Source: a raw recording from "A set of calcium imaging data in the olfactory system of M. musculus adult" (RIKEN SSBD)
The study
In vivo two-photon GCaMP imaging at several levels of the adult mouse olfactory system, comparing activity during nasal airflow (natural breathing, artificial sniffing or continuous flow) and during odors at several dilutions.

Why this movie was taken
It is one trial of a concentration series (butyric acid 1:300 to 1:8100, plus a no-odor blank). This trial is 1:300; odor and dilution are inferred from the file label. The mouse is tracheotomized, with artificial sniffing, one cycle per 0.6 s (inferred). GCaMP3 reports calcium in mitral/tufted cells, probably their dendrites in glomeruli (inferred). Both panels show the same 509 x 24 µm strip, 0.66 µm per pixel. Top: fluorescence in gray, lightly smoothed. Bottom: dF/F against the mean of 48-53 s, blurred by 4 µm: black no change, red +30%, yellow +80%, white +150% or more, blue -25%, cyan -50%. There are 207 frames, 0.106 s apart, each the mean of 3 scans, covering 48.0-69.8 s of a 73 s recording. Odor onset was not recorded; about 55 s is inferred from other trials; odor offset is not given. Motion, bleaching and detector offset are uncorrected.

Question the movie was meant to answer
Does calcium in the strip change around odor delivery or with the sniff cycle, and if so where, when and in which direction?

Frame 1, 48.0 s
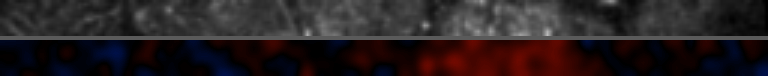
The strip probably crosses a row of glomeruli in the olfactory bulb, where axons of sensory neurons sharing one odorant receptor converge on the apical dendrites of mitral and tufted cells. Known physiology is that glutamate from those axons depolarizes the dendrites, calcium enters, and periglomerular and short-axon cells add inhibition, so each glomerulus can be excited, suppressed or left alone. GCaMP3 reports that calcium, with a decay of several hundred milliseconds that smooths a 0.6 s sniff cycle. Because the mouse is tracheotomized, airflow through the nose is set by the experimenter. Sniffs can drive the bulb even without odor, partly because many sensory neurons also respond to airflow pressure. The trial asks what a strong dose of butyric acid adds to that rhythm.

The odor is probably still several seconds away, yet the bulb is not uniformly quiet. One bright, finely textured territory right of centre, roughly 100 µm wide and so glomerulus-sized, sits about 10% above its own 48–53 s mean, while its neighbours show only small, patchy deviations near zero. Its dendrites therefore seem to be active together, perhaps in a sniff-driven or spontaneous calcium transient; one frame cannot separate these from slow drift or bleaching.

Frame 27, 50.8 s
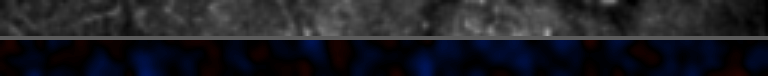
The glomeruli are pulsing once per expected sniff before any odor arrives. The bright glomerulus rises at 48.0, 48.5, 49.2, 49.8 and 50.3 s and falls below its mean between, an evenly spaced rhythm near 0.6 s that matches the inferred artificial cycle. Its swings run from about 12% above the mean to 10% below, so its bright start was one pulse of this series and not bleaching or drift.

Neighbouring territories carry a weaker version, only about 2–6% at their peaks. The left-end dendrites and those past the dark gap near them lag the bright glomerulus by roughly 0.1 s, while the territory just left of it rises nearly with it. The timing steps at territory borders, as expected if each glomerulus has its own receptor identity and airflow sensitivity, and not as a focus shift would do. In other anesthetized preparations, mitral/tufted excitation also follows respiration without odor [PMC5179112]. Without a sniff trace these pulses cannot be assigned to inhalation or exhalation. They set the background that an odor response must exceed.

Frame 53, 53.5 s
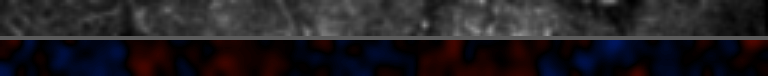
The glomeruli keep their sniff-like rhythm before the expected odor. The bright glomerulus peaks at 51.0, 51.6, 52.1, 52.8 and 53.4 s, about 6–9% above its mean, and falls about 4–7% below it between. The territory just past the dark gap near the left end follows with smaller pulses, the clearest about 5% at 51.6–51.7 s, and the left end pulses weakly on top of a slow sag to about 4% below its mean.

A whole glomerulus rising together each cycle fits airflow-driven sensory input to its mitral and tufted dendrites, followed by calcium clearance and perhaps local inhibition. The regular spacing argues against independent spontaneous bursts, and the fixed lag between territories fits different sniff-phase preferences better than a wave spreading along the bulb. Nothing here yet looks like a sustained odor response.

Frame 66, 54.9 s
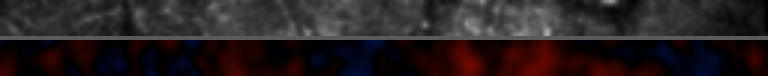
The bright glomerulus continues its 0.6 s rhythm up to the edge of the expected odor. It peaks at 53.9 s and again at 54.6 s, when it reaches about 11% above its mean, with a low of about 7% below near 54.2 s. After a brief dip at 54.8 s it turns up early, to about 7% at 54.9 s. That could be sniff-driven input to its mitral and tufted dendrites or the very start of odor drive, but it stays within the earlier pulses, so I would not call it a response. The territories between the left-hand gap and the bright glomerulus rise weakly together at 54.6–54.8 s and are patchy again by 54.9 s.

The swings are only a few percent and repeat every sniff-length cycle, so calcium entry and clearance can account for most of them despite GCaMP3's slow decay. The fine dendritic texture does soften at 54.0–54.1 s, so a small focus shift probably adds to that particular fall.

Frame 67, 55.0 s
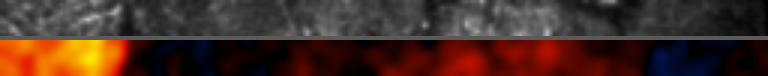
The glomerulus at the left end has switched on abruptly, and this is probably the first odor-driven response. Between two frames 0.1 s apart its calcium signal goes from about 1% to about 40–70% above its resting mean, many times its earlier sniff-like pulses of about 5%. The dendrites brighten in the raw fluorescence too, and the rise fills the visible 80 µm or so and stops sharply at the dark gap, while the territory just beyond stays near zero. A focus shift would hardly respect that border.

Such an all-at-once onset fits a synchronized volley from sensory axons carrying one receptor type, releasing glutamate onto many mitral and tufted dendrites together, so that calcium enters faster than GCaMP3 can clear. The timing matches the inferred odor onset, and the blank trial shows no such jump at this time, so a chance sniff-driven burst is unlikely. The bright glomerulus reaches about 15%, just above its strongest earlier pulse, which may be its own first odor drive.

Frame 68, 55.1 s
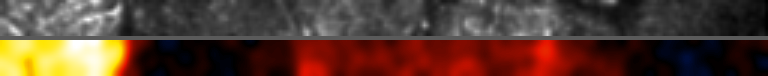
The left-end glomerulus is still loading calcium: within 0.1 s its dendrites go from about 40–70% to roughly 85–140% above their resting mean, with the raw texture brightening to match. Continued sensory input is probably opening more glutamate receptors and calcium channels, though GCaMP3 also lags the calcium, so part of this climb may be the sensor catching up. A second consecutive rise makes a one-frame artifact unlikely, but both frames fit within a single 0.6 s sniff.

The territory just left of the bright glomerulus now joins, from about 5% to 15%, with a fairly sharp border on its left. That is about three times its largest pre-odor pulse, so it is probably a weaker odor input arriving about 0.1 s later. The bright glomerulus edges up to about 19%, beyond any of its earlier pulses, so it too is probably being recruited, only more slowly. The territory between the gap and that border stays near zero, so the strong drive remains confined to particular glomeruli, as receptor-specific wiring predicts.

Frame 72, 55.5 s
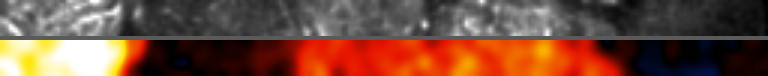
The bright glomerulus is now clearly part of the probable odor response. Its mitral and tufted dendrites climb from about 19% above their mean to about 35–60% by 55.4 s and nearly hold there, far above the earlier pulses. The raw dendrites brighten too, and the rise includes the dim right flank but stops at its slanted edge, which argues for calcium rather than a focus shift. It starts close to the left-end glomerulus but climbs more slowly and stays smaller. Low sensitivity is unlikely to be the reason, because in this series' weakest-dose trial the same glomerulus rises steeply to about 140%. A strong dose probably recruits inhibition onto it, or drives its sensory neurons toward depolarization block.

The left-end glomerulus finishes its fast rise by 55.2 s and then stays high, though its brightest parts exceed the display's ceiling, hiding further change. The territory left of the bright glomerulus wavers near 20–25%, then reaches about 33% at 55.5 s. The territory beyond the gap stays near baseline, arguing against general arousal or calcium spreading between neighbours. Everything still fits within one sniff cycle.

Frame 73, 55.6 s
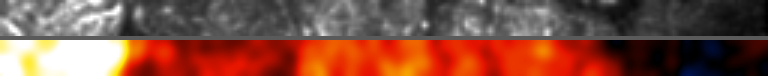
The territory beyond the left-hand gap, silent through the first half-second of the response, now rises within 0.1 s from about 5% to about 15–30% above its mean. The rise runs across its roughly 110 µm, so many dendrites probably received input together. It comes about 0.6 s after the left-end glomerulus switched on, so a second sniff is probably delivering more odor. It is about three to five times this territory's largest pre-odor pulse, so a focus shift is an unlikely source.

The territory left of the bright glomerulus climbs further, to about 43%, making its recruitment convincing. The bright glomerulus slips from about 46% to 36% at the same moment, so one glomerulus loses calcium while its neighbours gain it, which argues against one uniform boost. Tissue past its slanted edge stays near or below baseline. If the new rise lasts, the earlier silence beyond the gap was delay rather than insensitivity, weakening my argument against broad arousal or spread.

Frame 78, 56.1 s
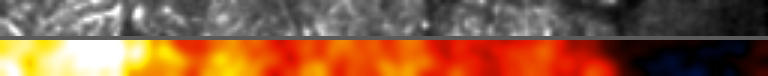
The glomerular territory beyond the left-hand gap is now convincingly recruited, in pulses spaced like the sniff. Its dendrites climb to about 45–60% above their mean by 55.8 s, ease to about 30–45% by 56.0 s, then jump to about 50–70% at 56.1 s. The territory left of the bright glomerulus sags and rebounds in the same frames. With the left-end onset at 55.0 s and the rise at 55.6 s, this second upswing keeps a spacing near 0.6 s, as if each inhalation delivers new odor while GCaMP3 only partly decays between.

The left-end glomerulus shares the pulse, easing from about 144% at 55.7 s to a low of about 119% at 56.0 s and turning up again at 56.1 s, so this dip looks like a trough between sniffs rather than adaptation. The bright glomerulus does nearly the opposite, from about 30% at 55.8 s to about 41% when the others are lowest and back to 34%, probably because inhibition or a different input phase shapes its cycle. Tissue past its slanted edge stays flat. My earlier view that drive was confined to a few glomeruli was premature: beyond the gap it was delayed, not absent.

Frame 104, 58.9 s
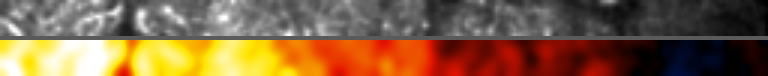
The glomeruli now follow a strong sniff-length rhythm, with sustained and fading responders separating beneath it. Left-end dendrites swing between about 100% and 140% above their mean every 0.6 s. Those beyond the left-hand gap build over a few cycles to about 110–135% at 57.0 s, then ease slightly, dropping by roughly 30–50 points between pulses. In other work, sensory axon calcium also shows inhalation-linked transients on a sustained signal [PMC8578712], so each sniff is probably renewing odor input.

The bright glomerulus pulses nearly out of step, peaking at 56.7, 57.2, 57.8 and 58.5 s when its neighbours are lowest. Its peaks shrink from about 35% to 24% and its lows from about 20% to 11%, leaving a sharp border with its still-active left neighbour. Falling receptor drive or periglomerular and short-axon inhibition from the stronger glomeruli could cause the fade, and inhibition arriving with each neighbour's pulse could also cut its rises short. The opposite timing across one border argues against a shared focus shift.

The left-end peaks hardly decline, so adaptation there is small. Tissue past the slanted edge remains unrecruited.

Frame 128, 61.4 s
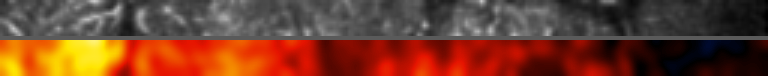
The left-hand glomeruli are losing calcium, probably because the odor has ended. Until 60.6 s their sniff-length pulses stay strong: left-end dendrites swing between about 92% and 135% above their mean, and those beyond the gap between about 60% and 105%. The next pulse, at 61.1 s, is already weaker, reaching about 117% and 76%, and by 61.4 s they have fallen to about 68% and 40%, below every earlier trough since their recruitment, with dimmer raw texture. The territory left of the bright glomerulus, whose pulses have shrunk from about 53% to 42%, drops to about 19%, exposing a border with its left neighbour. Loss of sensory drive with GCaMP3 decay would fit.

The bright glomerulus keeps pulsing nearly out of step, between about 6% and 20%, and its 61.4 s level of about 20% is one more such peak, no larger than those near 59.1 and 59.6 s. Its rise while the others fall rules out bleaching or a uniform signal loss, but it gives no sign of release from inhibition.

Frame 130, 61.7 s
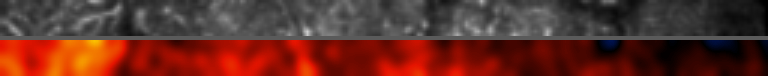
The left-hand glomeruli keep losing calcium, which strengthens the case that odor drive is ending. Over two consecutive steps the left-end dendrites fall from about 68% to 41% above their mean. Those beyond the gap fall from about 40% to 20%, well below the troughs seen since their recruitment, so an ordinary sniff trough does not explain this. Nearly halving in 0.2–0.3 s is at the fast end of what GCaMP3 decay allows, so input has probably dropped sharply, perhaps with some focus shift. The left-end glomerulus remains the most elevated, mainly because it started higher.

The territory left of the bright glomerulus does not share the fall: it holds near 19–23%, and the border with its left neighbour fades. The bright glomerulus eases from about 20% to 14%, as it does after each of its pulses. Another sniff cycle should show whether the left-hand dendrites rebound.

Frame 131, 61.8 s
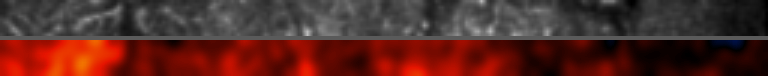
The left-hand glomeruli are still losing calcium, by a little less in each step, as expected if sensory drive has dropped and the remaining calcium and GCaMP3 signal are decaying toward rest. The left-end dendrites slip from about 41% to 31% above their mean. Those beyond the gap fall further, to about 13–16%, with a few warmer patches, approaching but not yet within their pre-odor range of a few percent. A third consecutive decline supports odor offset, though no full sniff cycle has passed since the fall began, so a rebound could still come.

The bright glomerulus barely changes, at about 13% overall, with its left half holding near 17% and its right half near 8%. It is simply not sharing the steep fall of the left-hand dendrites, which argues against a shared brightness loss; its level is compatible with its ordinary airflow-driven rhythm.

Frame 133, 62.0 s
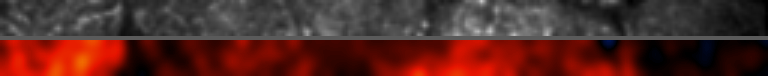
The bright glomerulus pulses again across its width while the left-hand glomeruli stay low, so butyric acid drive is probably ending while sniffing still reaches the bulb. Its dendrites rise from about 13% to 20% above their mean, and the right half and flank, near baseline at 61.8 s, join as the raw signal brightens slightly. The rise comes about 0.6 s after the 61.4 s high, with a low point between, continuing the rhythm it kept before and during the odor, as one airflow-driven input per sniff would produce.

Beyond the gap, the dendrites decline to about 5–15%, and the territory left of the bright glomerulus sags to about 10%. About one sniff cycle has passed since 61.4 s without a rebound there, strengthening the case for odor offset. The left-end dendrites hold near 30%: pure GCaMP3 decay should have lowered them further, so some input may persist, perhaps from lingering odor.

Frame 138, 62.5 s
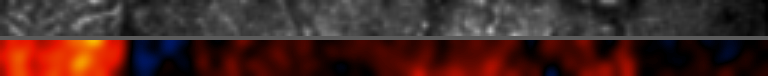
The left-end glomerulus is probably still receiving input while the other responders return toward rest. Its dendrites stay near 30% above their mean, then edge up to about 37% by 62.5 s, with the sharp border at the gap intact. Residual calcium and slow GCaMP3 decay should have lowered the signal over half a second, so this supports persistent drive, perhaps from lingering odor on its more sensitive receptors or from prolonged dendritic depolarization. My view that drive is ending therefore holds less well for this glomerulus.

Beyond the gap, the dendrites show no rebound, and a patch beside the gap stays slightly below its mean from 62.2 s. The bright glomerulus falls from about 21% to 9%, mostly by 62.3 s, as a brief sniff-driven input might.

The tissue past the slanted edge, silent throughout the odor, gives a pulse of about 10% at 62.2 s and is back near 1% by 62.5 s. That is three times its pre-odor pulses. A weak off-response is possible: some juxtaglomerular neurons in the mouse bulb fire at odor offset [PMC3578271]. Release from inhibition is another guess, and a focus shift could add to it.

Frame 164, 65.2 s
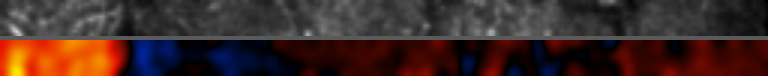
The left-end glomerulus is regaining calcium in pulses more than two seconds after the probable odor offset, so residual GCaMP3 decay cannot explain its signal. Its dendrites peak every 0.6 s or so, at 62.7, 63.3, 63.9, 64.5 and 65.0 s, reaching about 47–63% above their mean with lows rising from about 34% to 46%, still bounded by the gap. Each sniff probably drives it again, through lingering odor on sensitive receptors or raised excitability; refocusing may add a little.

Beyond the gap, the dip below baseline spreads across the territory by 63.9 s and persists at about 3–7%. In this series' two weaker-dose trials that did not recruit this territory it does not dip, although the left-end neighbour is just as active, so bleaching, shared drift or inhibition from that neighbour are less likely than an after-effect of its own response.

The tissue past the slanted edge, silent during odor, now pulses to about 9–13% each cycle, beyond its pre-odor range of about 3%, consistent with a weak off-response or release from inhibition. The bright glomerulus pulses to about 12–14%, much as before odor.

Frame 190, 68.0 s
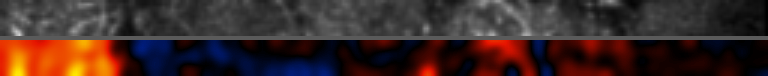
The left-end glomerulus keeps pulsing on a raised level rather than recovering from the odor. Its dendrites peak near 65.6, 66.3, 66.9, 67.5 and 67.9 s at about 47–58% above their mean, with lows of about 35–46%, some six seconds after the other responders fell. GCaMP3 would have decayed long before, and the regular sniff-like spacing favours continued airflow-paced input over a transient rebound. Butyric acid lingering in the nasal lining and acting on the most sensitive receptors could supply it, as could prolonged mitral/tufted depolarization. The blank trial shows no comparable tail here, so it follows odor and is not drift alone.

Beyond the gap, the dendrites remain roughly 2–8% below their mean. Past the slanted edge, the pulses shrink from about 8% toward 1–3%, so that weak off-like activity is ending.

The bright glomerulus brightens at 68.0 s only along an arched band where a curved process sharpens, while the left-end dendrites blur. Its average stays near 7%, so that is probably mostly a focus shift, not renewed odor drive.

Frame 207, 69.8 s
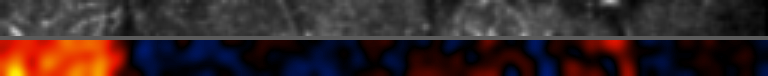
The left-end glomerulus is still active at the end of the movie, pulsing on a slightly lower level. Its dendrites alternate between about 27–31% (68.3, 68.9, 69.5 s) and 40–42% above their mean (68.7, 69.3, 69.8 s). That spacing is close to one sniff and continues the earlier rhythm, so airflow-paced input, perhaps still carrying lingering odor, probably sustains it. The territory left of the bright glomerulus alternates the other way, weakly positive when the left end is low, as different sniff phases would produce. The focal plane also moves near 68.0–68.3 s and after 69.3 s, so the depth of these last swings is less certain than their timing.

Beyond the gap, the dendrites remain about 1–7% below their mean, so any suppression has not reversed. The arched rise in the bright glomerulus vanishes by 68.3 s and partly returns at 69.5 s with the curved process, supporting a focus shift. Overall, the probable odor response differs by glomerulus: prolonged at the left end, transient elsewhere.

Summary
Sensory axons excite mitral and tufted dendrites within each glomerulus, while local interneurons can inhibit them; GCaMP3 reports the resulting calcium with a lag. From 48.0 to 54.9 s every territory pulsed about every 0.60 s, by up to about 12% in the bright glomerulus and less elsewhere, with its own phase. At 55.0 s the left-end glomerulus switched on, reaching about 109% by 55.1 s. The bright glomerulus rose to about 49% by 55.4 s, its left neighbour more gradually. Dendrites beyond the left-hand gap waited until 55.6 s, then built in sniff-length pulses to 110–135% at 57.0 s. The bright glomerulus faded while pulsing nearly opposite to its neighbours. From about 61.1 s the left-hand territories lost calcium, probably as odor drive fell. Dendrites beyond the gap then sat a few percent below baseline, tissue past the slanted edge pulsed weakly only after offset, and the left-end glomerulus kept pulsing at about 27–63% to the end.

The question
Yes for both, with limits. Calcium rises at the inferred odor onset (55.0 s) in particular glomeruli with different delays: strongest at the left end, later beyond the gap (55.6–57.0 s), modest and fading in the bright glomerulus (55.4–61 s), absent past the slanted edge until a weak rise after offset (62–66 s). The blank has no such onset, supporting an odor response. Most rises reverse at 61.1–62.5 s; the left end stays high (69.8 s). The lasting decrease is small, beyond the gap (after 63 s). A 0.60 s rhythm runs before, during and after odor, matching the inferred sniff cycle; its phase is uniform within territories and steps at their borders, which focus shifts would not do. Without sniff or valve records, which part of the sniff drives each pulse remains unknown. Percentages are probably underestimates, because detector offset is not subtracted.

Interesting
1. The left-end glomerulus stays active some eight seconds after the others fall, pulsing with each cycle. The tail is similar at all four doses (about 46–52% at 63.6–68 s) and absent in the blank, so it follows odor but does not scale with dose. Lingering odor on saturated receptors, or prolonged dendritic depolarization, could explain this. Image calcium in its sensory axons.

2. The bright glomerulus responds least at this strongest dose: it peaks near 50% here, 85% at 1:900 and 130–140% at 1:2700 and 1:8100. Stronger inhibition from newly recruited neighbours, or depolarization block of its sensory neurons, could do this; trial order could contribute. The difference is secure, the cause a guess. Image its sensory axons and block GABA receptors locally.

3. Dendrites beyond the gap start about one sniff late, build in steps, then sit about 3–6% below baseline. At 1:900 the delay grows to about 1.3 s, and at weaker doses and in the blank they neither respond nor dip. Less sensitive receptors probably need odor to accumulate over sniffs, and the dip seems to follow the territory's own response. Repeat the doses in shuffled order with sniff and valve signals and motion correction.

